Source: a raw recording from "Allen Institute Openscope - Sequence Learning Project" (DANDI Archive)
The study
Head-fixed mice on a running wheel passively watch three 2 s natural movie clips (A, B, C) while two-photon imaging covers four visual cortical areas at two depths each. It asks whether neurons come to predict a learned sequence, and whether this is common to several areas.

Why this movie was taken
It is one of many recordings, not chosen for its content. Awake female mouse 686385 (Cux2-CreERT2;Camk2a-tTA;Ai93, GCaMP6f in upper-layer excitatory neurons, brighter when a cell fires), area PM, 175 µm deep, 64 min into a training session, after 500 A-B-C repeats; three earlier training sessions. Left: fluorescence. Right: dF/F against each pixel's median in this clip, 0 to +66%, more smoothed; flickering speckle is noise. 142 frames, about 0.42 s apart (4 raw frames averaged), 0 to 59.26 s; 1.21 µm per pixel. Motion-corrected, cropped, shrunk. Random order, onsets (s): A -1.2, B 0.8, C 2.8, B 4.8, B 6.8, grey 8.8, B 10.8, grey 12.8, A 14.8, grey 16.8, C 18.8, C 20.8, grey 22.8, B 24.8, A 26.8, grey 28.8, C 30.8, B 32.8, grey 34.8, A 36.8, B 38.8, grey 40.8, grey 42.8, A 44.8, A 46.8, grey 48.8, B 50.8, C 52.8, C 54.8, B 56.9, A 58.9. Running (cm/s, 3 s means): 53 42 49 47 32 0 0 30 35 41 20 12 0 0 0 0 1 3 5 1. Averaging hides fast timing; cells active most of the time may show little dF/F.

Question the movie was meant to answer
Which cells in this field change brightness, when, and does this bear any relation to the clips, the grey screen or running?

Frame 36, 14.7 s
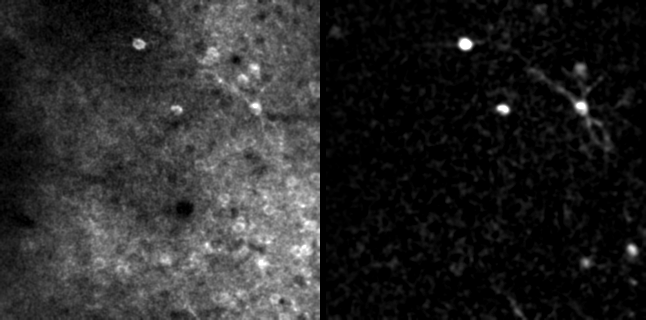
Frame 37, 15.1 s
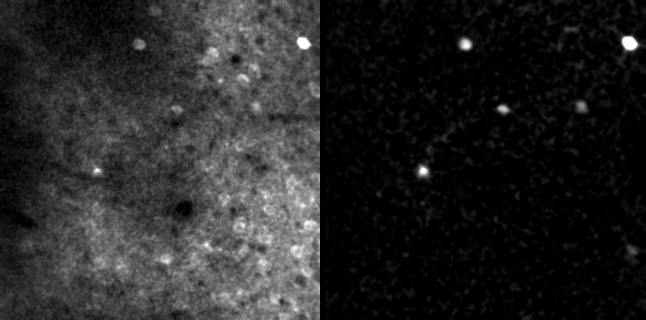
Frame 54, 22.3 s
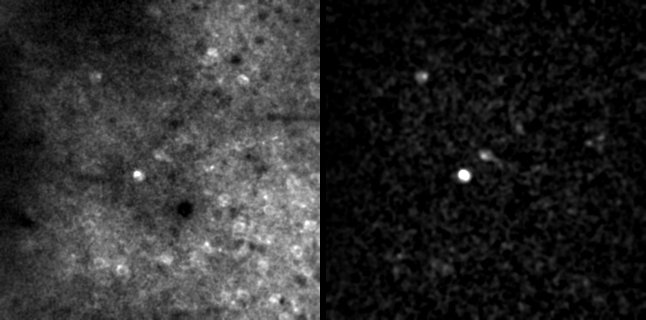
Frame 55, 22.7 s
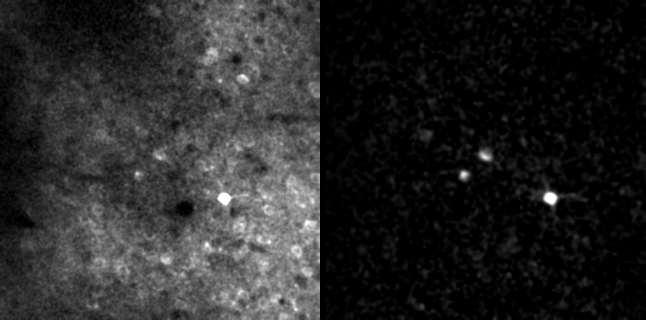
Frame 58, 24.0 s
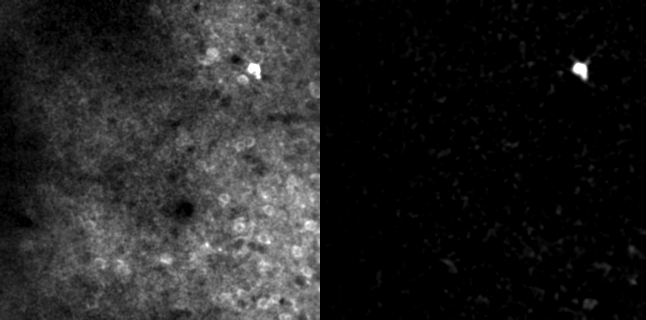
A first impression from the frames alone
Two grey-active PM neurons may depend on running in opposite ways. From the notes, the mid-field soma rises 0.4 s into the three greys that start with the mouse still or nearly still (17.2, 41.2, 49.2 s). It rises only 1.3 to 1.9 s into greys seen while running or slowing (14.3, 24.4, 30.7, 36.1 s), and was missed in the first running grey. The vessel-gap neuron starts at about 0 to 0.4 s in three running greys (8.8, 13.0, 23.1 s). It is silent in greys at 16.8, 34.8 and 40.8 to 44.8 s, and late (about 1.2 s) in the grey at 48.8 s. The contact sheets agree: only the vessel-gap cell is bright at 10.1, 13.4 and 24.0 s, and only the mid-field cell at 18.5 and 42.0 s. The preceding clip does not sort the latencies, since A and B each precede both early and late ones. Inference: locomotor state may decide which cell takes over when images disappear, for example through different inhibition. The vessel-gap cell's silence in the running grey at 28.8 s is an exception, a faint mid-field signal near 35.3 s may shorten one latency, and session time partly covaries with running.

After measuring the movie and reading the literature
Two grey-screen cells don't trade places with running
Two brain cells that fire when a movie is replaced by a blank screen looked as if running decided which one took over, but nine days earlier, in the same mouse standing still, both fired on the same 3 of 7 blank screens, so neither running nor a trade-off is needed; at most, one cell may fire later when the mouse runs.

Two neurons in upper layers of area PM fire mainly when movie clips give way to grey. The first reader proposed that running decides which takes over. Its timing is right. Across eight clip-to-grey changes, the mid-field soma rises at 0.4-0.8 s in the three that begin at rest, at 1.3-1.9 s in four with running or slowing, and fails in the first running one. The vessel-gap neuron, with its dendrites, rises at once in three of five running greys, late in one still grey, and is silent in four. Motion, focus and region choice do not explain this; the one-minute excerpt, with running mostly in its first part, could.

Missing first: fine-scale speed, pupil, gaze and further running minutes are not available, so no cause is tested and the latency effect is not replicated.

The switching interpretation fails the one available test. Nine days earlier the same field was recorded in a still mouse (rec_16015118). Event footprints match for both cells (r 0.93 and 0.98). Both were silent in four greys and then both fired in the next three, never one alone. Four of 203 ROIs showed this off-then-on pattern and none the reverse, against a chance mean of 0.14, without a global change in activity or image. So neither running nor silence of the partner is needed for the vessel-gap cell, and something other than running speed gated several grey cells in that minute (inference).

Evidence against my reading: in the main clip shared gating is absent (co-activity p = 0.21; peaks rho -0.36), and the upper-left grey cell fired in seven of eight greys while the others failed. Another cell responded in exactly the four fastest greys, as running dependence would predict, though its cross-session match is weak. Training lies between the sessions, so running might matter on the later day only. I therefore claim only that running is not required, and that the main-clip link of the vessel-gap cell (p about 0.1-0.2) is no better than a link to clip time.

One lead survives. The mid-field cell responded within 0.8 s in six of six still responses and after 1.3 s in four of four running or slowing ones (p = 0.005 post hoc; 0.04 counting failures). Of seven cells with enough responses it alone shifted by more than a frame.

No paper on this dataset was found. The nearest work opened reports mixed running correlations in PM, with pupil giving the same picture (PMC8967903); V1 studies show state-dependent dynamics and diverse effects under grey. This is a small new case of known heterogeneity.

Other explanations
1. Running oppositely gates the two cells. For: 3 of 5 running greys with early vessel-gap onset vs 0 of 3 still; mid early only when still; cell (123,266) responded in exactly the four fastest greys (8.8, 12.8, 22.8, 28.8 s; rho of latency with running -0.87) and its matched position was silent in all 7 still greys of rec_16015118, although its match across sessions is weak (footprint r 0.78 at an odd offset). Against: joint firing in stillness; vessel-gap silence in 2 of 5 running greys; both active in 3 of 8 greys; p = 0.20. About 10%, because the sessions are nine days apart.
2. Running delays the mid-field cell only. For: full separation; among 7 cells with at least 4 responses it has the strongest running link. Against: post hoc; 3 s speed bins (the mouse probably stopped within the 12-15 s bin); rho with clip time -0.62; no replication. The upper-left cell also separates, but by less than one frame (0.4 vs 0.4-0.6 s), and of the other five responders none separates. About 25%, compatible with the best explanation.
3. Slow drift within the clip. For: (305,249) and (123,266) responded only before 31 s (rho with time 0.71, 0.74), vessel-gap rho 0.60; joint switching without running in rec_16015118. About 40% for the vessel-gap cell, part of the best explanation.
4. Competition between the two cells. Against: joint firing in 3 of 7 greys; mid late at 28.8 s with vessel-gap silent. About 3%.
5. Preceding clip. A and B each precede responses and failures; C before grey gave vessel-gap responses 3 of 3, too few. About 10%.
6. Motion, focus or neuropil. Against: shift <= 0.2 px, equal image correlation, neuropil weight irrelevant, dendrites visible. About 2%.

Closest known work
Nearest: PMC8967903 (opened), Allen data in six visual areas including VISpm: neurons positively, negatively and non-monotonically tuned to running coexist in every area; net negative correlation in VISpm during stimuli, more varied without; pupil gave almost identical results. Same: area, calcium imaging, mixed running signs, arousal account. Differs: correlation of activity, not latency; blank gaps between stimuli were discarded. Left as new: only the untested possibility that one grey-preferring cell shifts its onset with running, and a joint switch of four grey cells in a still mouse.
PMC11289260 (opened in part), V1 electrophysiology: locomotion changes onset and offset dynamics. Differs: V1, sub-second, no grey-preferring cell delayed by about 1 s in the passages read.
PMC5946730 (opened in part), V1: diverse effects of locomotion on pyramidal baseline under a grey screen. Differs: V1, steady grey.
PMC10849505 (opened in part), V1 sequence learning with grey gaps. Differs: V1, gratings, prediction question.
PMC9481246 and PMC8397750 (not opened, abstracts only): behavioural variability and drift; unstable gain of natural-movie responses across weeks.

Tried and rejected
Motion, focus, brightness and duplicate-frame artefacts: none found. ROI and neuropil choice: latencies stable. General running delay: of 7 cells with at least 4 responses, only the mid cell is delayed by more than a frame. Reciprocal switching as a requirement: rejected by joint firing in 3 of 7 greys. Shared gating in the main clip: not found (7 co-active frames vs 4.2 by chance, p = 0.21). Of six main-clip cells followed into rec_16015118, four switched and two were silent throughout. Global activity or focus change behind the silent greys: not found; active ROI-frames fluctuate without a step, image correlation 0.986-0.991. Cross-mouse latency: too few grey-preferring cells (2 in the running AM mouse at 0.1-1.3 s; 2 and 1 in still LM movies at 0.4-1.9 s), confounded by area and mouse.

